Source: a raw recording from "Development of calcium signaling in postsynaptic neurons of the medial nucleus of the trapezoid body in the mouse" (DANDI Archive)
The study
The authors image calcium in neurons of the medial nucleus of the trapezoid body (MNTB), an auditory brainstem relay driven by the calyx of Held, in slices from mice aged one day to three weeks (hearing onset about day 12). They give transmitter receptor agonists or trains of electrical stimuli to ask how calcium signalling through these receptors changes with age.

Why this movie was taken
It is one of many recordings, here a postnatal day 7 mouse (sex not recorded) given DHPG, an agonist of group I metabotropic glutamate receptors. Time and dose of application are not stored. Widefield GCaMP fluorescence, brighter when calcium rises. Left: fluorescence at fixed contrast, not bleach-corrected. Right: change from the first 40 s, smoothed and roughly bleach-corrected using the last 40 s; dark grey is no change, black -5.7%, white +17.1%. The clip runs 0 to 594.9 s in 100 frames, about 6 s apart (every second raw frame, pixels binned 4x4). Motion is not corrected: paired light and dark edges suggest tissue movement, slow darkening may be bleaching, and bands or uniform shifts may be optical. Scale not recorded. It was not chosen for what it shows and may be uneventful.

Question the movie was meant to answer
Does fluorescence in MNTB neurons change during a recording with DHPG at this age, and if so when, in which cells and with what time course?

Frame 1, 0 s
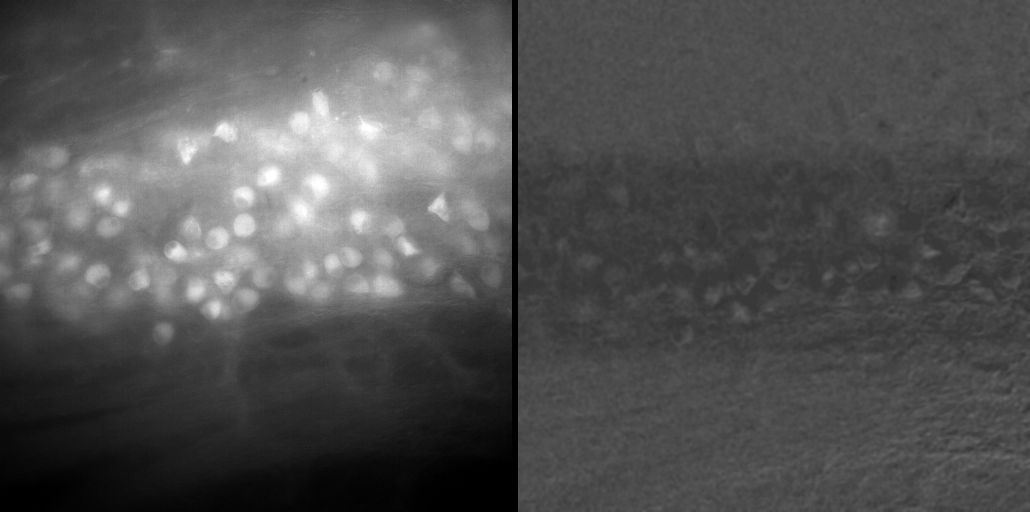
The medial nucleus of the trapezoid body crosses the field as a band of densely packed, rounded cell bodies, most of them probably principal neurons. From other work, each principal neuron is driven by one giant glutamatergic terminal, the calyx of Held, and sends inhibition to other auditory brainstem nuclei. At P7 most neurons already have one dominant calyx (PMC6722190), but the ear canal is still closed to sound and normal drive comes from spontaneous cochlear bursts, which a slice lacks.

DHPG bypasses the synapse and activates mGluR1 and mGluR5. Through Gq and phospholipase C, these receptors generate IP3, which releases calcium from the endoplasmic reticulum; they can also open cation channels and depolarise the cell, letting calcium in. A response could therefore be a single peak, a plateau or oscillations, differing between cells.

At present the neurons appear to be at rest. GCaMP brightness varies among somata, but this mixes expression, focal depth and resting calcium, so bright cells, including a few angular ones, need not be active. The nucleus sits close to its average for the first 40 s; only the flanking tissue is slightly high, in straight bands that ignore the tilt of the nucleus and so look optical. A few somata are marginally bright, and paired edges on one side suggest tissue movement, so I see no clear calcium response yet.

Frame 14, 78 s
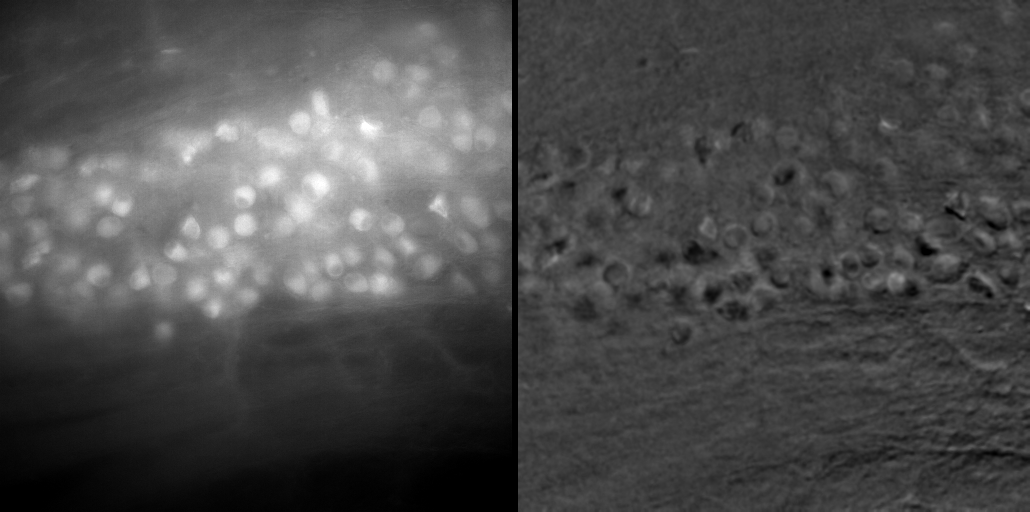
The neurons as a group show no convincing calcium response; the tissue instead seems to be shifting under the objective, probably in depth as well as sideways. Between about 36 and 54 s, many somata develop dark centres with bright rims or paired edges, and the pattern then deepens more slowly to 78 s. Fibres beside the nucleus acquire matching light and dark edges. Some cell outlines sharpen while neighbouring somata dim, as expected if different cells are moving into and out of focus.

One soma behaves differently. The bright cell next to the small angular neuron holds its level until 48 s, then loses about 4.5% of its fluorescence by 78 s, fastest at first. The loss fills the whole soma, without the paired edges of a sideways shift. That could be calcium falling from an elevated starting level, although a move in depth could also dim it.

No soma shows the added GCaMP signal expected of group I mGluR activation. The small angular neuron and a few round cells brighten only gradually, along with the drift. Perfusion changes or slice deformation could move the tissue; DHPG may not have arrived yet.

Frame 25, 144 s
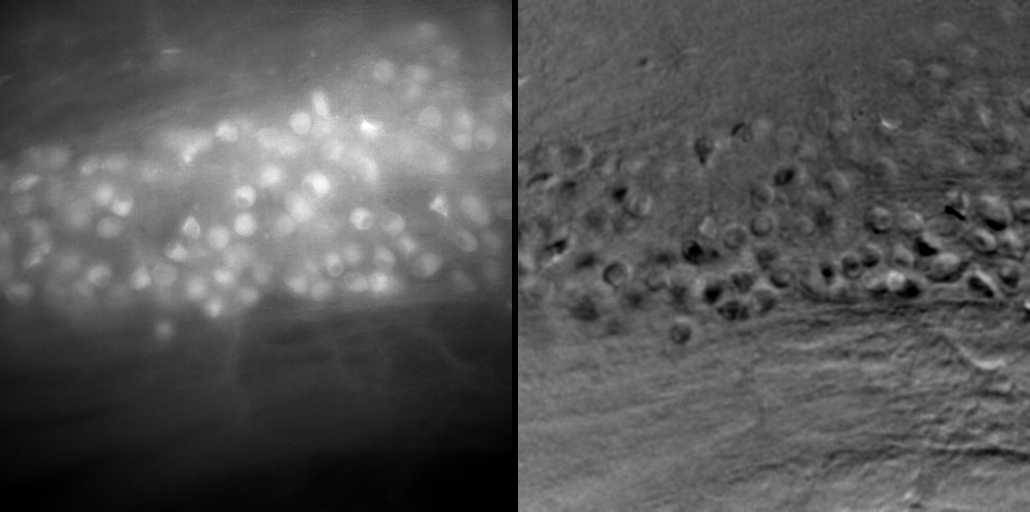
The MNTB somata still show no recognisable individual response to DHPG. The same cells keep their dark centres, bright rims and paired edges, which deepen until about 132 s, so slow tissue drift still explains most of them. The soma beside the small angular neuron continues its slow fall, and no soma fills with added GCaMP signal.

Two field-wide changes differ in kind. At 120 s the tissue on both sides of the nucleus brightens for one 6 s step and is back by 126 s; this haze forms straight bands rather than following the tilted nucleus, so it is probably stray light. From 138 s the whole field lifts, nucleus included. By 144 s the uncorrected nucleus is about 1.6% above its 132 s level, reversing its steady fading, and the flanks have also risen.

The lift follows no soma or process. A shared calcium rise should be larger where there is more GCaMP, so fluorescence or optics of an arriving solution is at least as likely. It may mark DHPG delivery, but nothing here identifies it.

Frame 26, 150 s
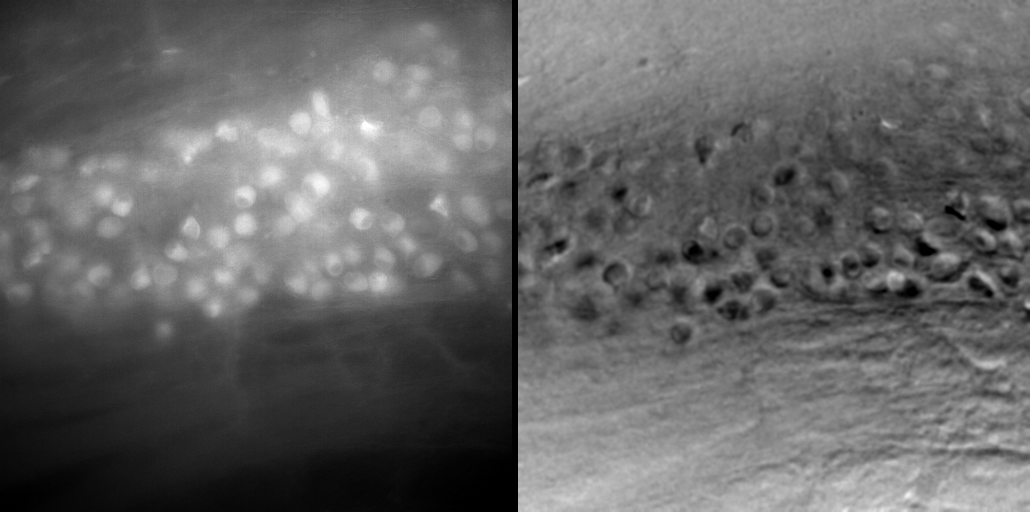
The MNTB neurons remain without a detectable calcium response: between 144 and 150 s each soma keeps the same dark centre, rim or paired edge, and neither the small angular neuron nor the few brighter round cells gain signal. The cell pattern is almost identical in the two frames, so the tissue drift has also nearly stopped over this step.

What changes is the tissue flanking the nucleus, which brightens on both sides within about 6 s, most strongly far from the cell bodies, where GCaMP fluorescence is lowest. Fibre outlines keep their contrast and simply ride on the raised background. A glial or axonal calcium rise would be expected to pick out processes or spread from cell to cell; this one is smooth and appears on both sides together, so it supports the earlier reading of added stray light. A weak, diffuse neuropil signal cannot be strictly excluded, but nothing here points to mGluR-driven release.

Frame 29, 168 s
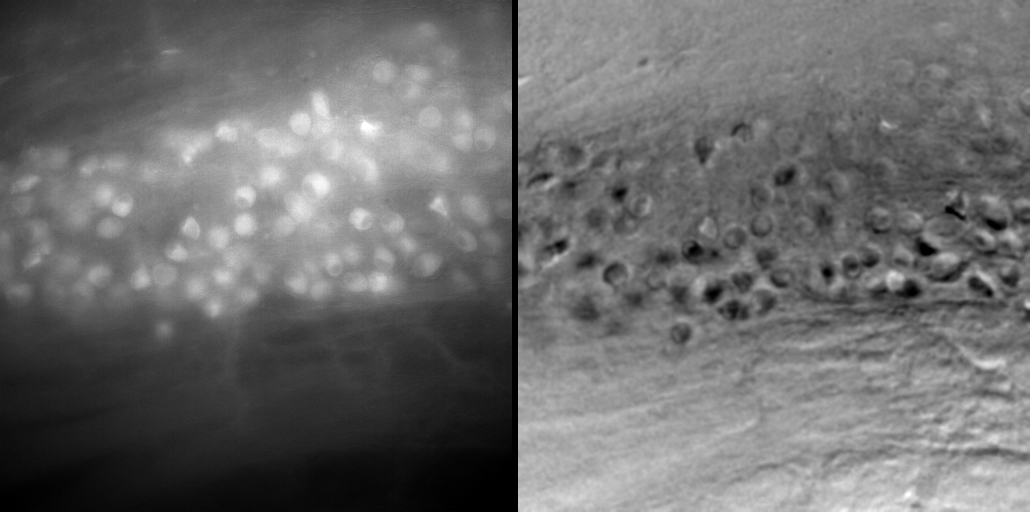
The whole field reaches a raised level between 150 and 168 s, cell-rich nucleus included, while individual MNTB neurons still show no calcium response of their own. Uncorrected fluorescence in the nucleus is about 2.4% above its level at 132 s despite continued bleaching, and the flanking tissue stays bright with only small wavering.

Each soma along the fibre border keeps its dark centre, bright rim or paired edge. The one bright round cell beside a dark neighbour shows no peak, decay or oscillation of the kind mGluR-driven store release would give. None of the measurable somata gains more than about 1% over its surroundings relative to the period before 132 s.

A calcium rise shared by GCaMP-filled neurons should add most light where GCaMP is densest. This lift adds roughly as much light to dim fibre tissue as to the bright nucleus, so solution fluorescence or another optical change is the likelier cause. A diffuse neuropil signal cannot be excluded. The timing could mark DHPG delivery, but the movie does not report it.

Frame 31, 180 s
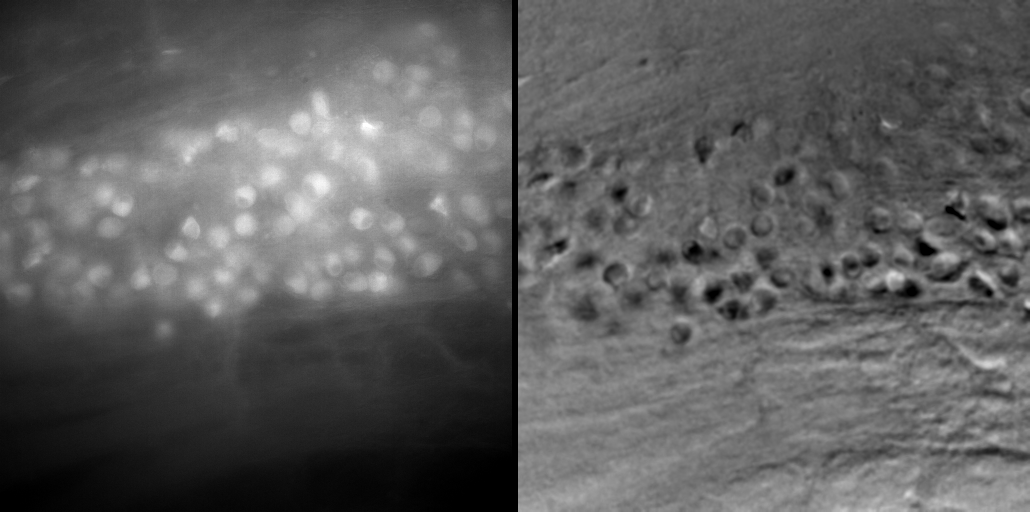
The MNTB neurons still show no detectable calcium response of their own. From 168 to 180 s each soma keeps its dark centre, bright rim or paired edge, and the small angular neuron and the bright round cell at the fibre border neither gain nor lose GCaMP signal relative to their surroundings.

The tissue flanking the nucleus brightens slightly by 174 s, then falls back on both sides by 180 s, while the fibre outlines keep their contrast. The fall is smooth, shared within about 6 s and arranged in straight bands that ignore the tilt of the nucleus. Axons or glia clearing calcium would not respect such bands, so fluctuating stray light explains it.

The fall is only partial, however. The field, nucleus included, remains above its level at 132 s, so a sustained lift persists beneath the flicker. With the haze reduced, no soma stands out from it. A shared optical change, perhaps from the perfused solution, fits better than store release in particular cells; a diffuse neuropil signal remains possible.

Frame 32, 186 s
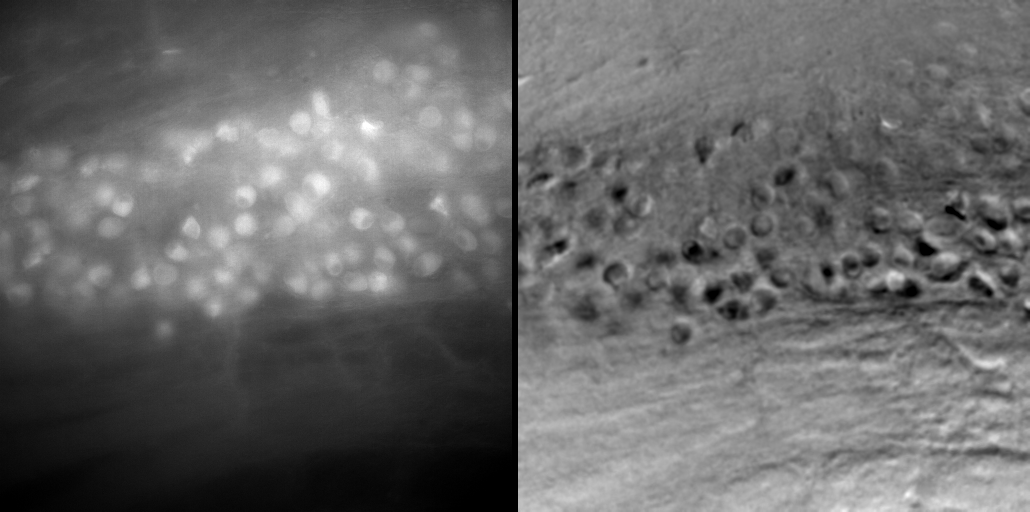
The MNTB neurons again show no detectable calcium response to DHPG between 180 and 186 s. Along the fibre border, each soma keeps the same dark centre, bright rim or paired edge. The bright round cell and its dark neighbour are unchanged, and the faint somata at the nucleus's outer margin rise no more than the tissue around them.

The flanking tissue has brightened again on both sides, undoing the fall seen at 180 s, while the fibres keep their contrast. A haze that drops and returns within single 6 s steps, across regions containing different cells and axons, is hard to attribute to mGluR signalling. IP3-driven release would probably begin in particular cells and spread or decay at differing rates. Fluctuating stray light remains the better explanation, though synchronous, diffuse neuropil activity is not formally excluded. Whether DHPG has reached the neurons yet still cannot be told.

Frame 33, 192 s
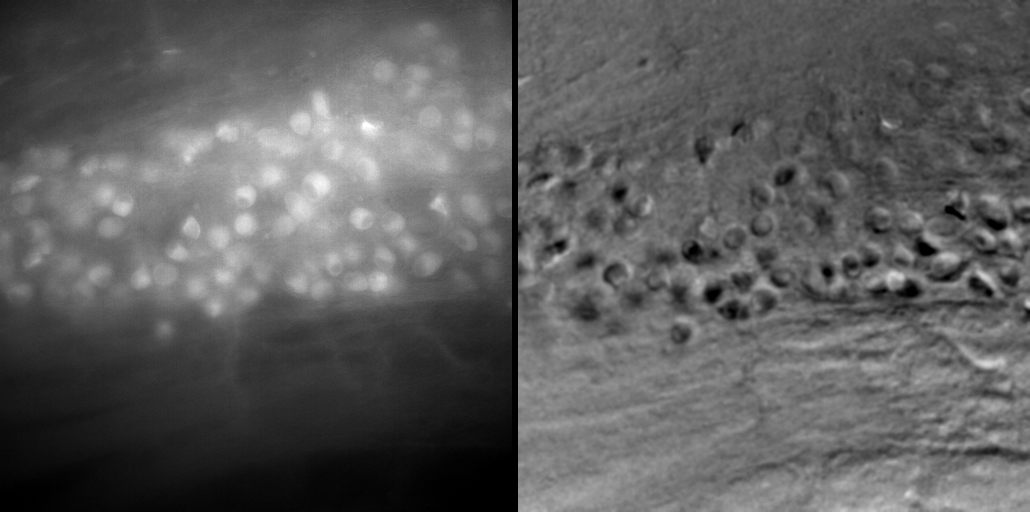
The MNTB neurons still show no detectable calcium response to DHPG from 186 to 192 s. The cluster of dark somata at the fibre border, the isolated soma just outside it, the small angular neuron and the bright round cell all keep their patterns, with none filling with GCaMP signal or decaying relative to its neighbours.

The tissue on both sides of the nucleus has dimmed again, reversing the rise at 186 s, while fibre outlines hold their contrast and the cell-rich band changes less. This second fall within one 6 s step makes the haze a repeated fluctuation rather than a building response. Calcium clearance in axons or glia would probably leave some structures brighter than others, so varying stray light remains the likelier cause. DHPG may not have reached the cells, or their response may be too weak to see.

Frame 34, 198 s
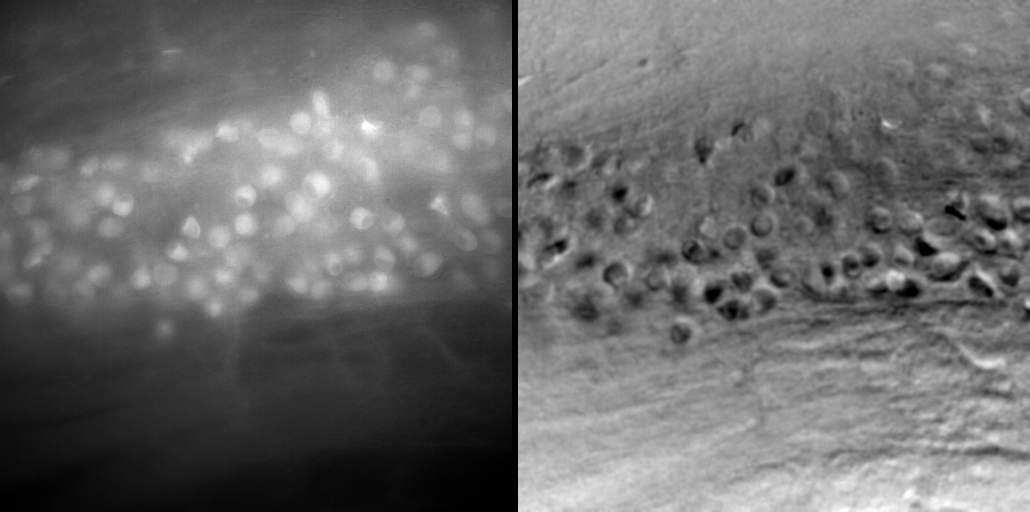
One neuron fires a distinct calcium transient at 198 s: the soma beside the small angular neuron, which had been dimming since about 48 s, gains about 2.9% within a single 6 s step. The added GCaMP signal fills the cell body evenly, with no paired edge, and its neighbours do not change, so this is a real rise in that cell rather than drift. Store release through mGluRs could produce it, but so could a spontaneous burst of spikes opening calcium channels; without a drug time the two cannot be told apart. Sampling every 6 s may also have missed the true peak.

The other somata, including the dark cluster at the fibre border, the isolated soma outside it and the bright round cell, keep their patterns.

The flanking tissue brightens again on both sides while individual fibres keep their contrast. This is the same haze that rose at 186 s and fell at 192 s, so fluctuating stray light remains likelier there than axonal or glial calcium.

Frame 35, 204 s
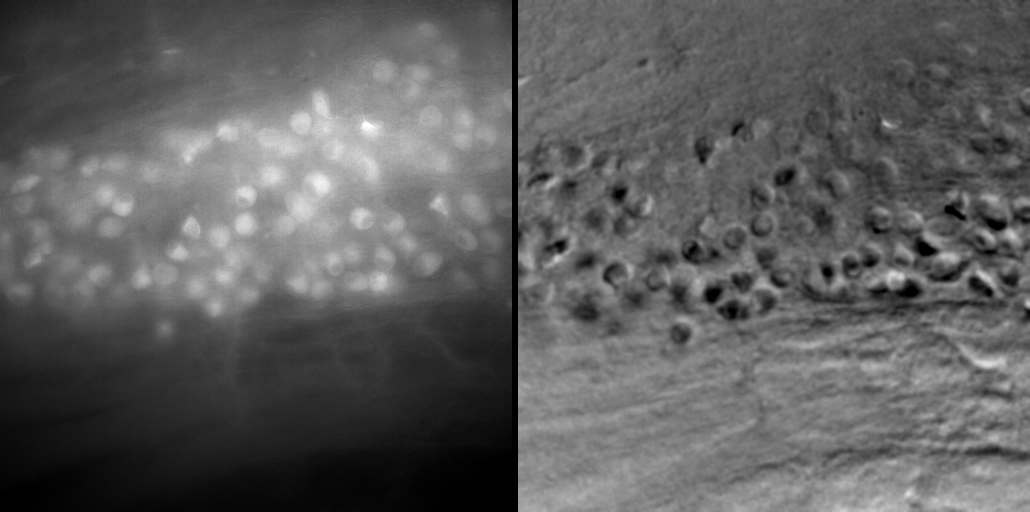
The neuron that fired at 198 s is already recovering: its GCaMP signal has fallen from about 2.9% to 2.0% above its earlier level by 204 s, without any change of position. A one-step rise followed by slower decay is what a calcium transient looks like through GCaMP, as pumps and exchangers clear the cytosol and the indicator lets calcium go. It stays confined to that soma, beside the small angular neuron. Neither the dark cluster at the fibre border, the isolated soma just outside it nor the bright round cell joins in, so nothing suggests a wave or a shared response.

The tissue flanking the nucleus has dimmed again on both sides, cancelling the brightening at 198 s while single fibres keep their contrast. This is the same reversible haze as before, so fluctuating stray light explains it better than axons or glia clearing calcium in unison. Whether DHPG triggered the transient or it was spontaneous remains open.

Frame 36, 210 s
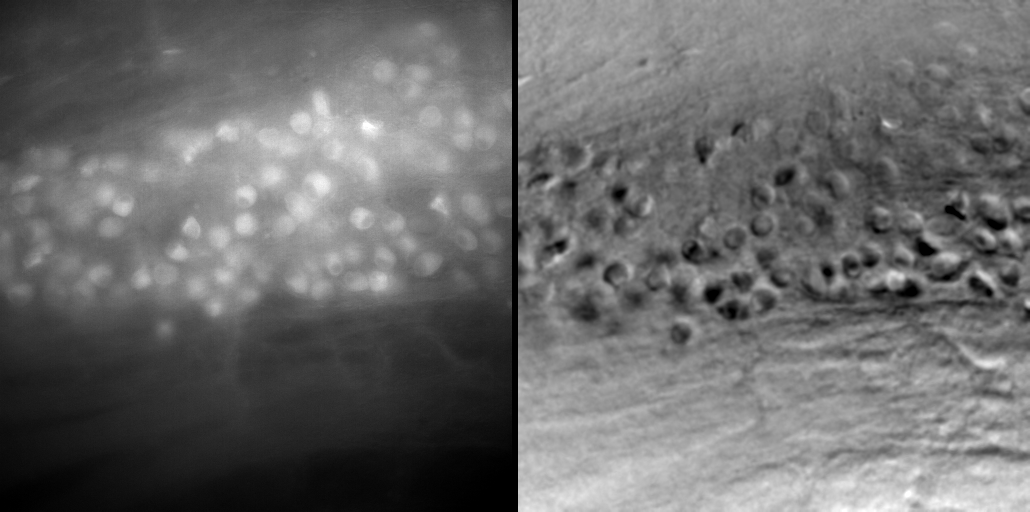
The neuron that fired at 198 s continues a slow recovery, still about 1.7% above its earlier level at 210 s. The decay has slowed after its first step, as lingering cytosolic calcium or slow release and clearance would give; with one sample every 6 s these cannot be separated. No other soma rises: the dark cluster at the fibre border, the isolated soma just outside it, the pale angular cell and the bright round cell all keep the same shading.

The flanking tissue has brightened again on both sides, while the cell-rich band barely changes and individual fibres keep their contrast. mGluR-driven release would be expected in cells that carry both receptor and sensor. A rise that is weakest among the GCaMP-rich somata and strongest where baseline fluorescence is lowest fits added stray light better, and it repeats the earlier reversible haze. Diffuse signalling in axons or glia remains formally possible. One cell's transient does not show whether DHPG has arrived.

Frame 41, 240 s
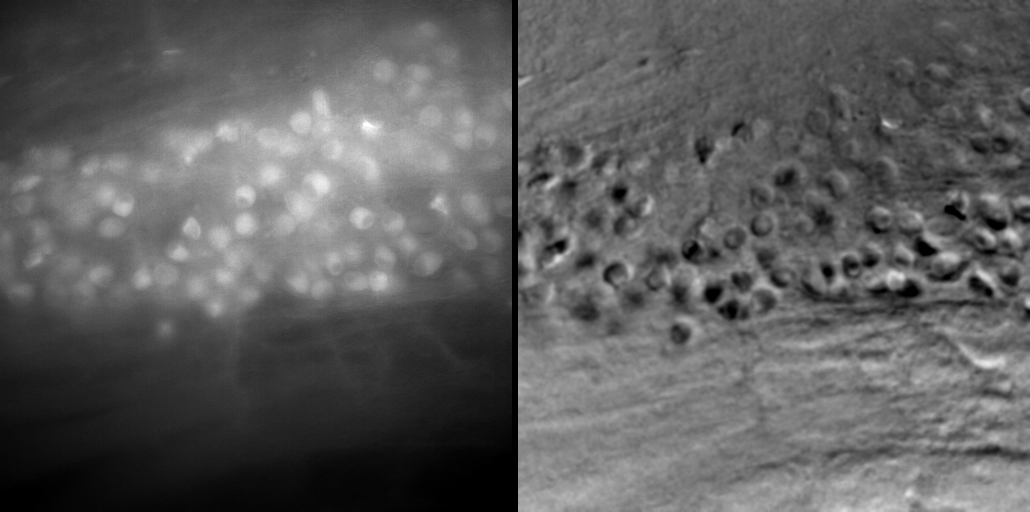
A second neuron produces a calcium transient at 216 s. This round soma in the nucleus gains about 1.8% in one 6 s step, then falls to 0.8% at 222 s and 0.3% by 234 s. The signal fills the cell without paired edges and leaves its neighbours unchanged. It decays faster than in the neuron that fired at 198 s, which still holds about 0.7% at 240 s. Separate cells firing at separate times could reflect mGluR-driven release with variable delays, or sporadic spiking unrelated to DHPG; two events cannot decide it.

Around 234 s a few other mid-nucleus somata alter their shading. One sharply dark soma becomes paler while nearby cells gain or lose rims. Mixed light and dark changes at cell edges fit a slight local shift better than added calcium.

The flanking tissue dims at 216 s, is brighter from 222 to 234 s, then dims on both sides by 240 s with fibre contrast intact. The haze still behaves like fluctuating stray light, with no sign of a signal spreading from the active cells.

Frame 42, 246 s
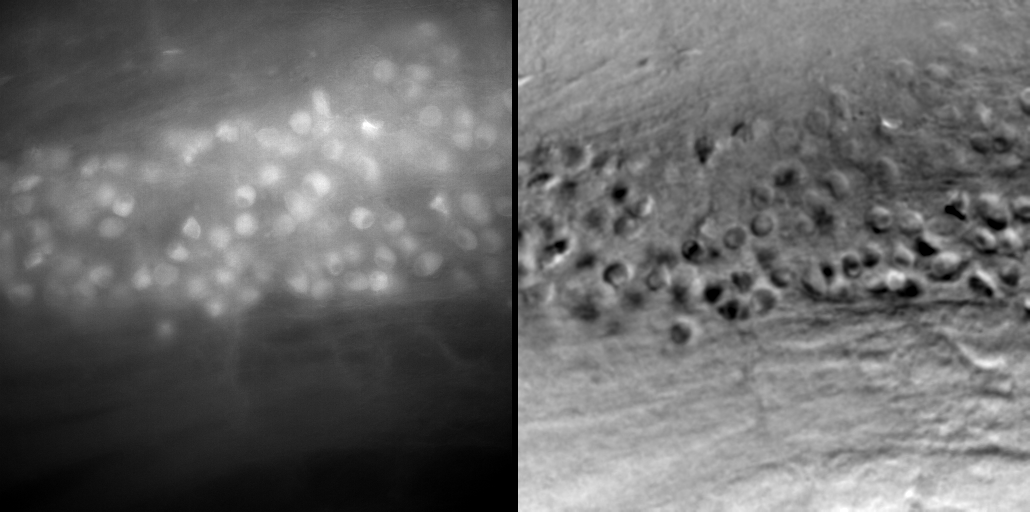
The MNTB neurons show no detectable calcium response to DHPG between 240 and 246 s. The dark cluster at the fibre border, the isolated soma just outside it, the pale angular cell and the bright round cell all keep their shading. The mid-nucleus somata that altered around 234 s also hold steady. A transient store release would probably have begun to decay there, so this stability fits a small, lasting focus shift better, though a weak plateau remains possible.

The flanking tissue brightens again on both sides, most strongly far from the cell bodies, while single fibres keep their contrast and the cell-rich band barely changes. This reverses the dimming at 240 s within one 6 s step, as the haze has done repeatedly, so fluctuating stray light remains likelier than axons or glia raising calcium together. Whether DHPG has reached the neurons still cannot be told.

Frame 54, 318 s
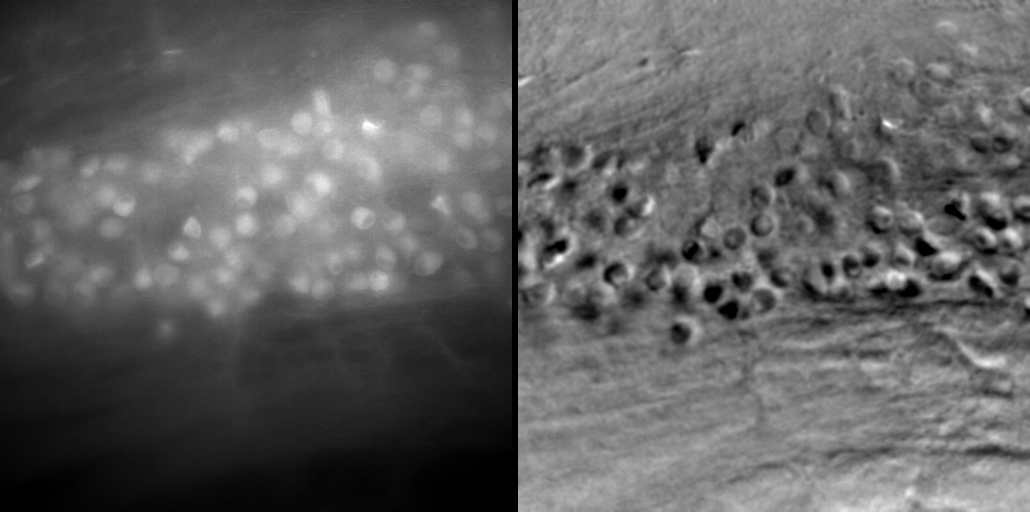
A third cell shows a calcium transient at 270 s: a blurred soma at the nucleus's outer margin, against the elongated bright cell, gains about 1.9% in one 6 s step and is back to its earlier level by 282 s. The glow is broad and smooth, as from a cell below focus, and no neighbour changes with it. It is briefer than the earlier transients and, like them, could be mGluR-driven or spontaneous.

At 294 s the slice makes a brief mechanical excursion. All somata jump together by roughly a fifth of a cell diameter, against the direction of the slow drift, so outlines near the fibre border soften and the long pale fibre-like process almost loses its contrast. By 300 s they are back apart from a slight sideways offset. A jump this uniform is not calcium release; its cause is unknown.

From 312 to 318 s the shared lift present since about 138 s begins to fall across nucleus and flanks alike. A drop so even across cell-rich and cell-poor tissue fits solution or light leaving the field better than neurons clearing calcium.

